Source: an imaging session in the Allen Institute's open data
# Where the image ends: a band of offset cells and a slow descent into rest in mouse visual cortex

A flashed picture gives the visual cortex two events, its arrival and its departure. In this mouse the departure had a place of its own. About 160 µm deep in primary visual cortex (V1), 29% of neurons responded mainly when a picture vanished. Only 55 µm further down, 4% did.

The recording was made on a day when the mouse's task no longer paid. The animal gave up within about twenty minutes and began to take long rests. Its cortex went on reporting the pictures and their changes much as before. The large changes in the circuit came with rest. Over half a minute of stillness, a group of cells in and near layer 1 came alive, and the end of each picture set off a growing dip and rebound at every depth imaged.

## The circuit and the experiment

V1 receives signals from the eye through the thalamus, chiefly in layer 4, and passes them up to layers 2 and 3. Layer 1, at the surface, holds few cell bodies, and these are inhibitory. They sit among the dendrites of deeper cells and the fibres that carry feedback and arousal signals.

The mouse, a female of six and a half months, made the calcium indicator jGCaMP8s in excitatory and inhibitory neurons alike, concentrated in their cell bodies. Eight planes, each 400 µm across and stacked from 26 to 261 µm deep, were imaged about 11 times a second. They held 3,579 neurons once likely duplicates were set aside. Activity is given as ΔF/F, the percentage rise in fluorescence over a cell's recent baseline. Averaging over many flashes resolves differences in timing much finer than one imaging frame, although absolute latencies are uncertain by about 25 ms.

For an hour the mouse, head-fixed but free to run on a disc, watched one of eight natural images flash for 250 ms every 750 ms. The image changed 334 times, and 216 flashes were omitted. In training, a lick within 750 ms of a change earns water. In this extinction session it earned nothing. Five minutes of grey screen came before and after the images.

All measurements below come from this one session in one mouse. Cell types were not identified.

## A thin band of cells signals that the image has gone

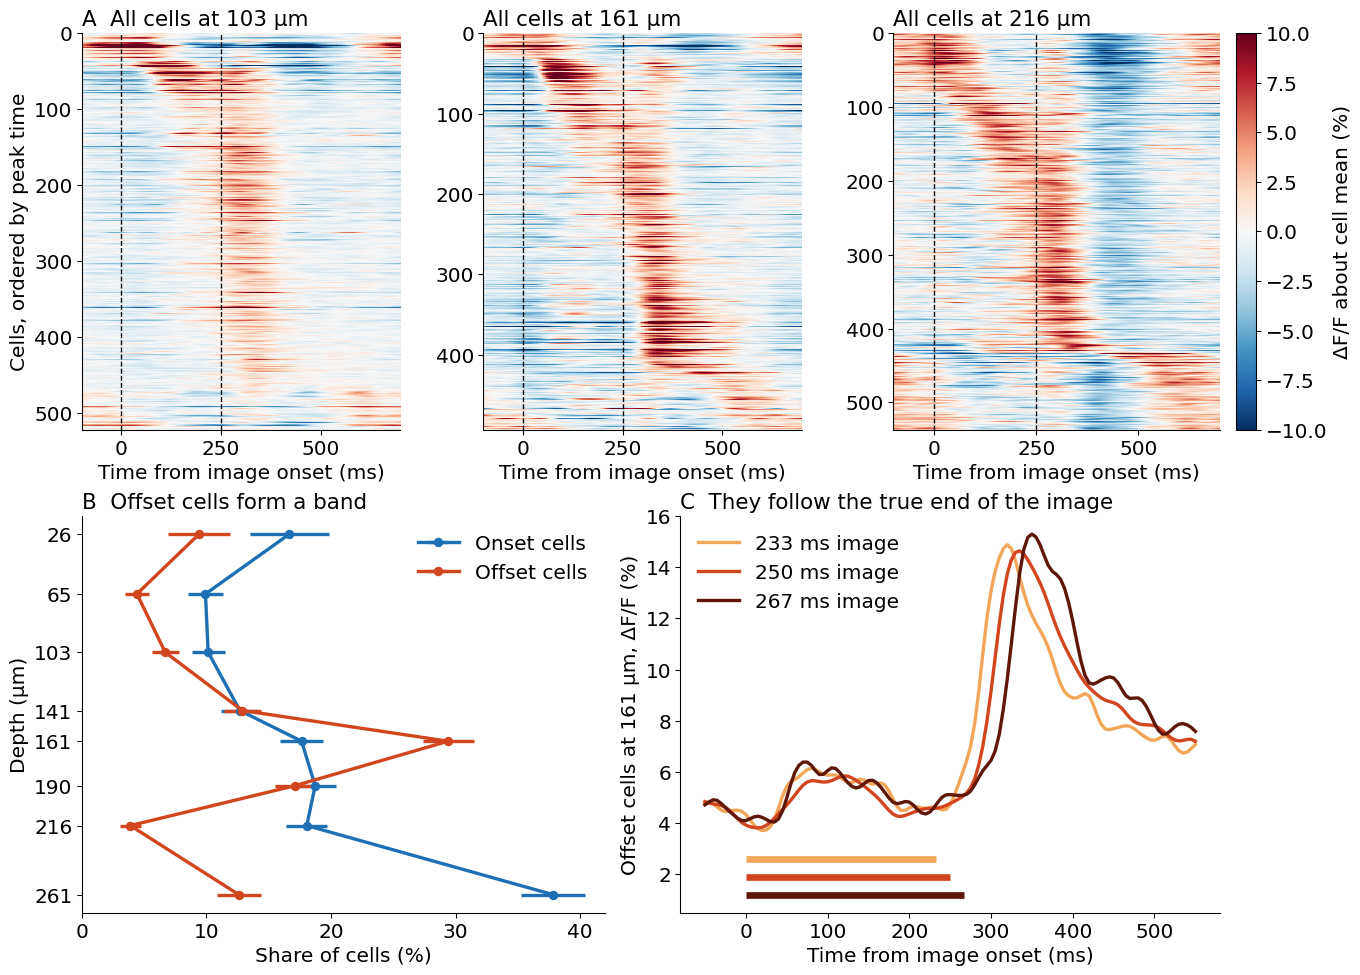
*A: average activity of every cell at three depths, with the image on between the dashed lines. Cells are ordered on one half of the trials and shown on the other. B: share of onset and offset cells by depth. C: offset cells after images of slightly different length, marked by the bars.*

Call a neuron an offset cell if, averaged over all images, its activity reliably steps up by at least 3% ΔF/F when the image ends, and by more than when it begins. Onset cells are the converse. The column held 440 offset cells (12%) and 610 onset cells (17%).

Below layer 1, onset cells became commoner with depth, from 10% at 65 µm to 38% at 261 µm. Offset cells formed a band. They made up 7% of neurons at 103 µm, 13% at 141 µm, 29% at 161 µm, 17% at 190 µm and 4% at 216 µm, with a smaller recovery to 13% in the deepest plane. Many cells above and below the band also peaked near the end of the flash, but most of those had been climbing while the image was still on. The exact shares therefore depend on the moment at which the step is read, ranging from 17 to 29% at 161 µm and from 1 to 11% at 216 µm.

The cells in the band were answering the disappearance itself. The display happened to vary the length of the flash between 233, 250 and 267 ms. Their response reached half height at 287, 301 and 321 ms, so 33 ms of extra image delayed it by 34 ms. Its latency, a little over 50 ms, matched that of onset cells in the same plane. When a flash was omitted, they gave no response at the time it would have ended.

They also carried information about what had gone. The typical offset cell in the band responded to the end of three of the eight images, and 47% had no detectable onset response to any image. Unlike onset cells, they did not favour a new picture. Onset cells rose by 14% ΔF/F for the first flash after a change and by 9% for repeats. Offset cells in the band rose by about 9% after either.

The band appeared in both halves of the hour, in all four quarters of the field, in dim and bright cells, and whether or not the glow of surrounding tissue was subtracted. It was less populous during running and spread more evenly over 161 and 190 µm, but it kept its lower edge, with 14% of cells at 161 µm against 2% at 216 µm on running trials alone.

A possible source is direct thalamic drive. To a cell that prefers a particular pattern of light and dark, the return to grey is a contrast step in its own right. The short latency fits this: onset responses reached half height at about 55 ms at 161 and 190 µm, against 70 to 90 ms in the planes above and below. The band may therefore be the upper part of the thalamic input zone, near the border of layers 3 and 4. That is a guess. The stated depths are shallow for layer 4, although cell bodies were already densely packed at 65 µm and became distinctly larger at 261 µm, which suggests that they understate the true position.

## In a still mouse, the end of an image sets off a dip and rebound

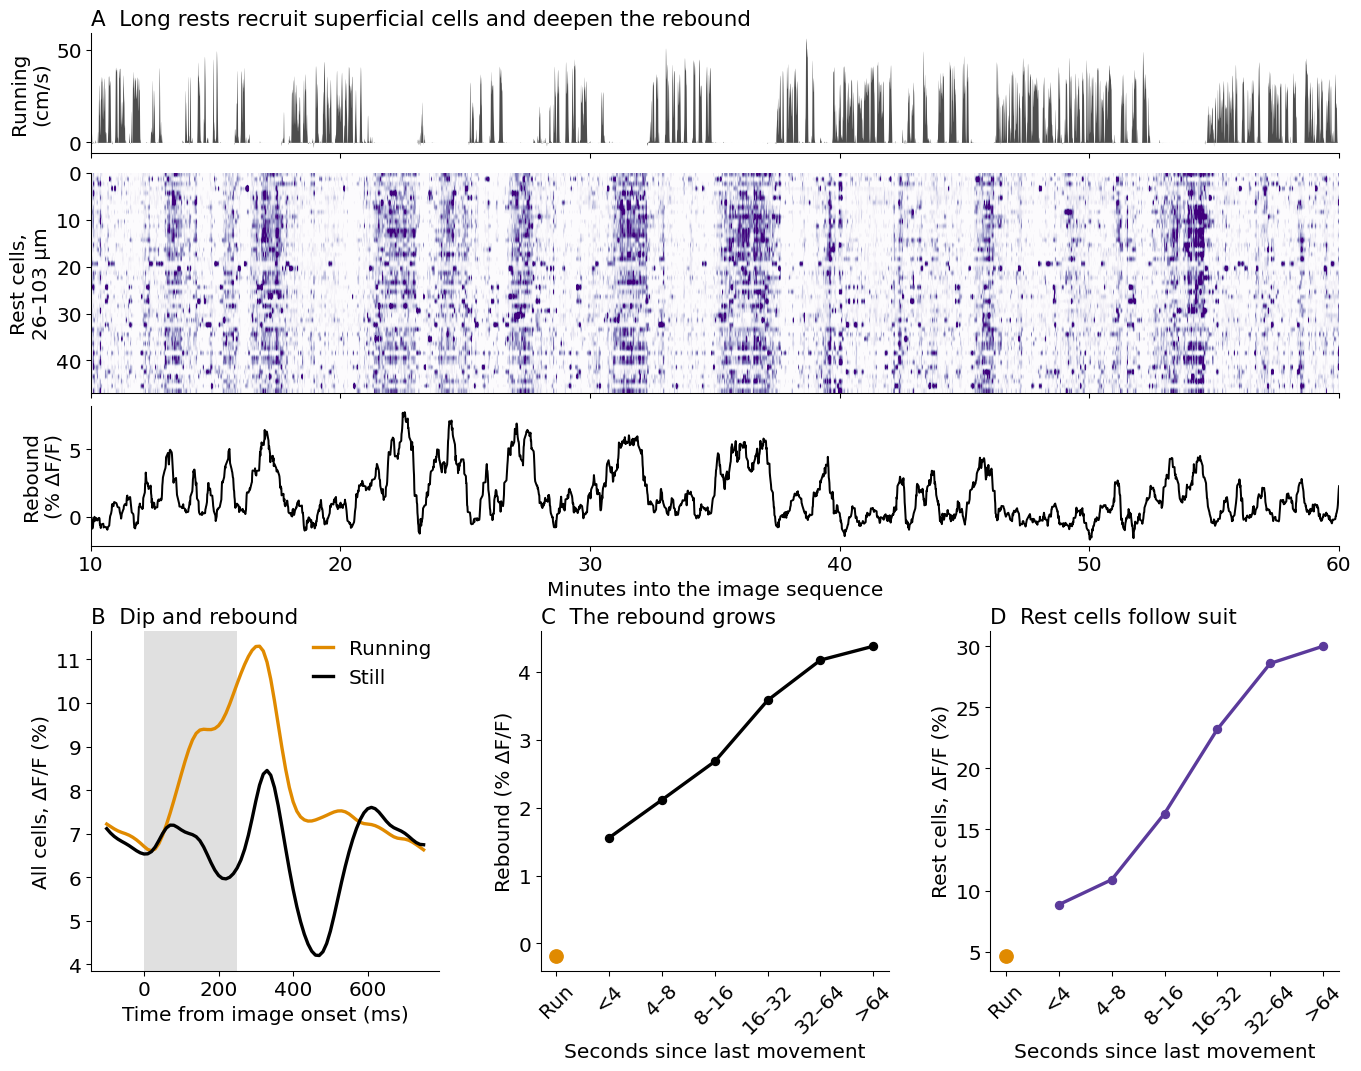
*A: running, the activity of 47 superficial rest cells, and the size of the population rebound over fifty minutes. B: mean response of all cells, with the image in grey. C and D: both signs of rest build over tens of seconds.*

While the mouse ran, population activity climbed through each flash, peaked just after it and subsided. When it was still, the shape was different. The response of onset cells fell by more than half, from 11.8% to 5.4% ΔF/F. The band's offset cells were spared. They reached about the same peak from a lower start, so their step grew from 7.3% to 9.4%. In the resting cortex, average activity barely rose during the picture, and the main response was a brief peak after it had disappeared.

After that peak, activity dropped below its pre-image level. It reached a trough about 210 ms after the image ended and rebounded 150 ms later, to a little above where it had begun. The rise from trough to rebound averaged 3.0% ΔF/F across all cells during stillness and −0.1% during running. It followed 85% of flashes in the still mouse, against a chance-like 46% in the running mouse, and all eight images produced it. Thirty percent of cells took part reliably, including nearly 60% of those in the two deepest planes.

Stopping was only the beginning. The rebound measured 1.6% in the first four seconds after the last movement, 2.7% after 8 to 16 seconds, and 4.4% after more than a minute, a length that about seven rests reached. The wheel was equally motionless throughout, so the circuit was following a slower internal change, most likely falling arousal, although the pupil was not measured. The rebound did not grow steadily across the hour. It came and went with each rest.

The offset peak and the rebound were 290 ms apart, about one cycle at 3.5 Hz. Other work has shown that familiar images evoke oscillations of around 5 Hz in mouse V1, accompanied by weaker onset responses (Journal of Neuroscience, 2021, PMC8018737). This may be a relative of that rhythm, with a synchronous volley recruiting inhibition in cortex or thalamus and cells firing again as it wears off. There are two differences. The earlier studies also found the rhythm, somewhat weaker, in moving mice, whereas here running removed it. And here it was heavily damped: during omitted flashes the rebound was only 0.3%, so each image had to start it afresh.

## Layer 1 holds cells that come alive in long rests

Most cells that cared about the animal's state preferred running. In all, 317 neurons were at least 10% ΔF/F more active during running than during rests longer than 20 seconds, and most of them lay at 190 µm or deeper. Another 87 showed the opposite preference by the same margin, about 55 of them in each half hour taken alone. Shifting the behaviour in time relative to the cells typically produced one or two such rest cells, and never as many as 30.

Rest cells were concentrated at the surface. They made up 24 of the 138 neurons in the sparse layer 1 plane (17%), against 1.8% of the neurons beneath it. The 47 that lay in the top three planes switched on and off as a group. Their mean activity was 5% ΔF/F during running, 9% just after stopping, 16% after 8 to 16 seconds and 30% after a minute, much the same time course as the rebound. Within long rests, the two also fluctuated together over several seconds, though modestly (correlation 0.33).

Slow brightening can come from changes in blood vessels, but this looks like firing. The surrounding tissue brightened by only 0.3% while these cells brightened by 23%, and brief calcium fluctuations increased in 45 of the 47.

The position of the layer 1 cells makes them very likely inhibitory. Work that matched activity to gene expression in V1 found that some superficial inhibitory types, including one subtype of neurogliaform cell and a layer 1 type expressing the peptide VIP, are most active in still, synchronised states (Bugeon and colleagues, Nature, 2022, PMC9279161). The rest cells may belong to these types. One guess is that they inhibit the dendrites of deeper cells and so help to weaken onset responses. They could equally be fellow passengers, responding to the same slow withdrawal of arousal signals.

## The mouse all but stops responding to changes, and V1 does not

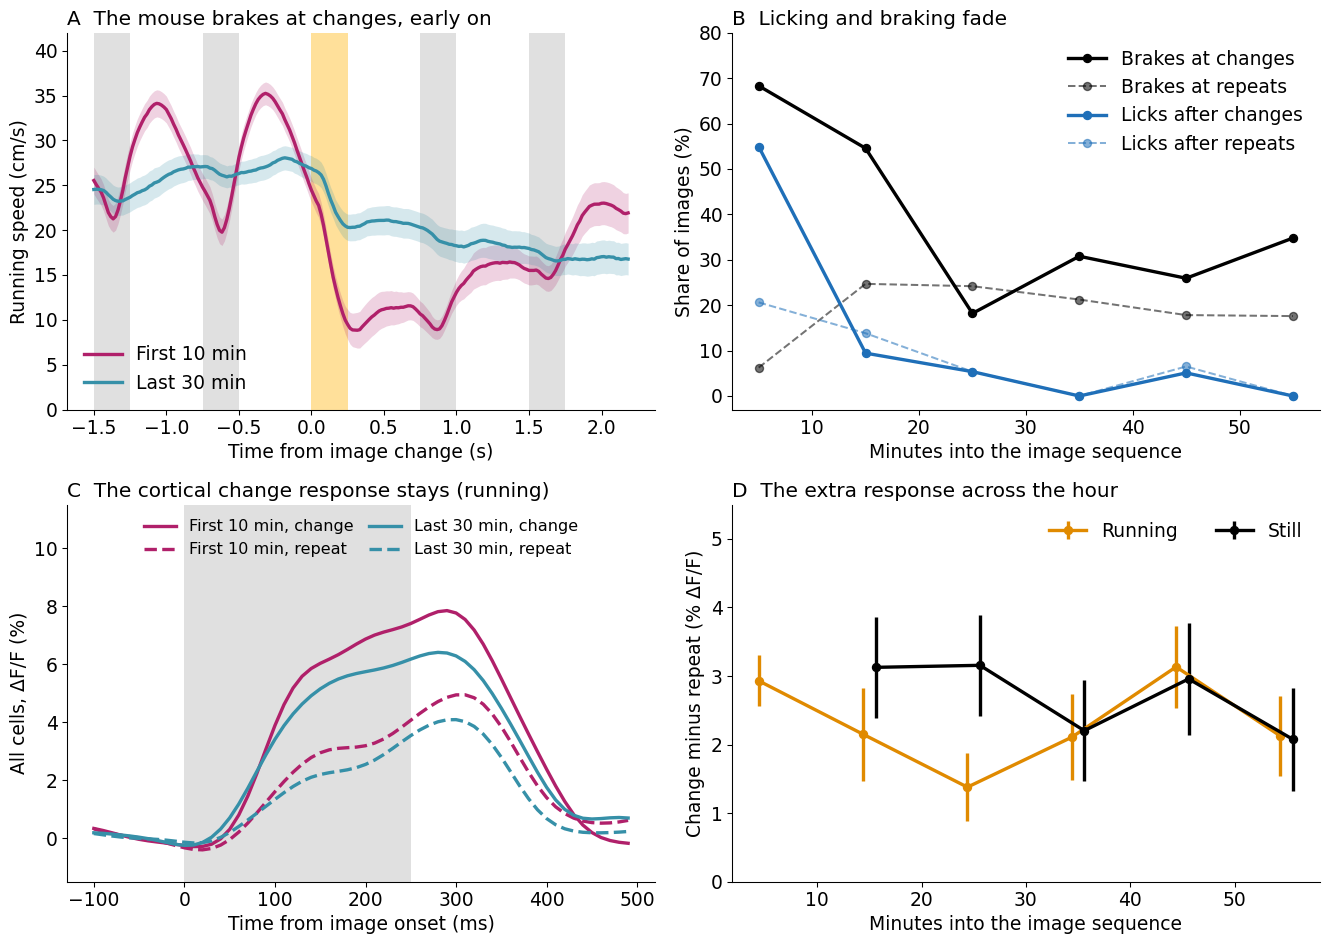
*A: running speed around an image change (yellow). B: licking and braking across the hour; licks are counted up to 1.5 seconds after the image appears, and a brake is a fall to less than half the preceding speed. C and D: the cortical response to changed and repeated images. Shading and error bars are standard errors.*

The mouse began the hour still doing the task, but slowly. In the first ten minutes it licked within 1.5 seconds of 28 of the 51 changes (55%), against 21% of repeats. The typical lick took 0.9 seconds, so only 8 were prompt enough to count as correct. Its legs answered sooner. It braked at 28 of the 41 changes that caught it running (68%), against 6% of repeats, and 22 of those brakes were followed by a lick. It also paced itself to the flashes, slowing ahead of each one and speeding up between them, with a swing of 10 cm/s.

Licking went first. It followed only 9% of changes in the second ten minutes, and the last half hour held one correct lick in 173 changes. By then the swing was 1.4 cm/s at a similar average speed. The mouse braked at 32% of changes and 19% of repeats, a small remnant of the early difference. With no rewarded session to compare, this decline cannot be separated from simple tiring.

The cortical change signal survived. With the mouse running, a changed image drew 3.0 ± 0.4% ΔF/F more from the average cell than a repeat did in the first ten minutes, and 2.8 ± 0.3% more in the last half hour. On held-out running trials, the population distinguished a change from the preceding repeat with 94% accuracy early and 91% late. Even in the still mouse it managed 81%.

The extra response was spent after one flash. It was proportionally largest near the top of the column. In the running mouse, changes evoked about three times the response to repeats in the top two planes, compared with 1.5 to 2 times at 161 µm and below. Adaptation to the repeated image, accumulating from one synaptic stage to the next, would explain both facts and would need no reward. Reward is known to enhance V1 representations over days (Current Biology, 2020, PMC7237886). Within this hour, the loss of the behaviour probably took place in circuits that read V1.

Two observations qualify this. Responses to changes and repeats alike shrank by roughly 15 to 20% between the early and late running periods, although baseline fluorescence rose by about as much, for unknown reasons, so the cells may not have fired less. And about a second after early changes, 4% of cells brightened and 6% dimmed, a pattern that had vanished late in the session. It could be a signal of expected reward. But it came with hard braking, was about four times stronger when the mouse licked, and was patchy across the field, so the movements themselves, or a shift of the tissue, are at least as likely.

## Omission responses are ramps that nothing interrupted

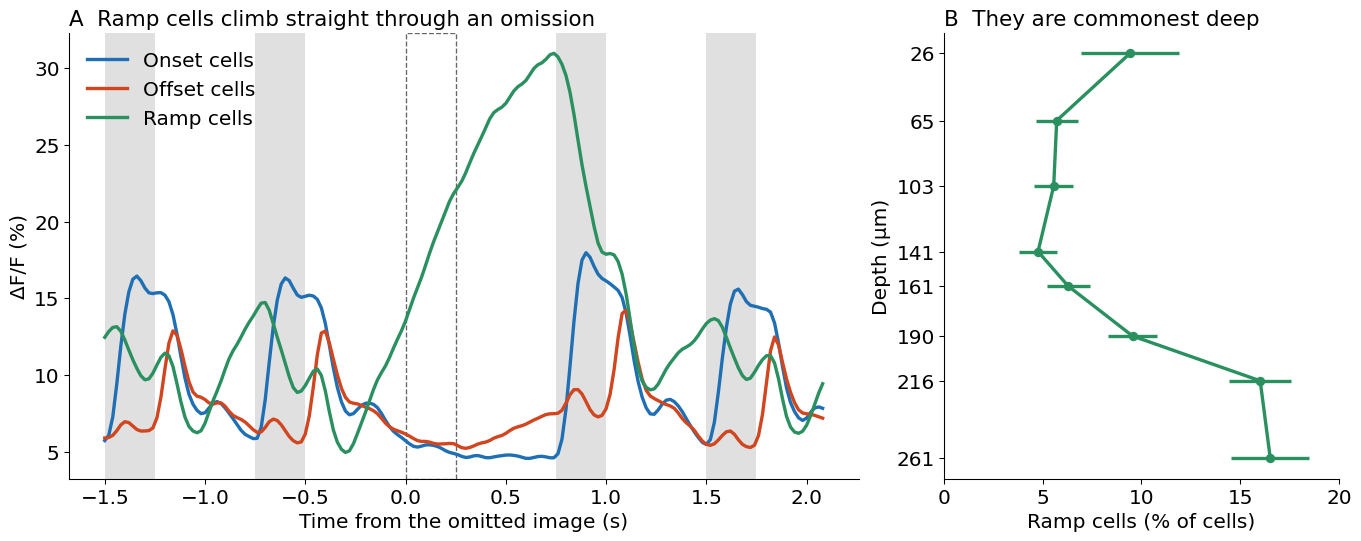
*A: three groups of cells around an omitted flash (dashed box). B: share of ramp cells by depth.*

When a flash failed to appear, 322 neurons (9%) became markedly more active. As a group they did not mark the moment of the omission. They were already climbing at 30% ΔF/F per second before the image was due, and continued at 32% per second just afterwards, until the next image cut them off. Nearly all of them also rose during ordinary gaps between flashes.

These cells behave as if images suppress them and grey releases them. When the image sequence finally ended, 82% of them were more active in the following minute than in the minute before, against 30% of other cells. Their ramps did not fade as the mouse lost interest: on running trials they measured 15% ΔF/F early and 18% late.

Such ramps are known in VIP inhibitory cells in this task (eLife, 2020, PMC7043888), and electrical recordings likewise show V1 firing rising without a break through omissions (Science Advances, 2025, PMC12094227). The notable feature here is depth. Ramp cells made up 16% of neurons at 216 and 261 µm, against 6% between 65 and 161 µm. Stillness added to this excess: at 216 µm about three times as many cells ramped in the still mouse as in the running one. The deep ramp cells are too many to be VIP cells alone, so many are probably excitatory cells recovering from inhibition. Only nine ramp cells were also rest cells, about what chance would give.

## Image preferences hold while the state swings

Of 1,535 cells that were selective among images in the middle of the session, 70% had the same favourite in the first and last twenty minutes. Two interleaved samples of the same periods agreed for 75%, so most apparent switching was measurement noise. On running trials alone the figures were 61% and 71%, which points to some real drift. It mattered little to the population. A readout fitted to the first ten minutes still named the image on 95% of flashes in the last ten, where chance is 12.5%.

Trial-to-trial fluctuations were weakly shared. The average correlation between two cells was 0.029 during running and 0.048 during stillness. It fell only slightly with distance, from 0.036 for near neighbours to 0.027 beyond 300 µm in the running mouse. That pattern suggests a common input to the whole patch more than tight local clusters. The shared activity of rest cost the image code little: the same readout was right on more than 99% of running flashes and 96% of still ones.

## What the session suggests

This column divides the flash cycle among partly separate populations at different depths. Onset cells report a picture and emphasise a new one, a band of offset cells reports its removal, and ramp cells, commonest deeper down, fill the gap until the next. That arrangement outlasted the animal's interest in the task. The largest change in the circuit came with rest, built over tens of seconds, and was undone when the mouse ran again. A comparison of early with late extinction that ignored those rests could easily mistake a resting cortex for one that had learned.

The offset band is the result most in need of repeating. It was seen at one site, with eight images, and whether it is a general sublayer of V1 or a feature of this patch of the visual field remains open.

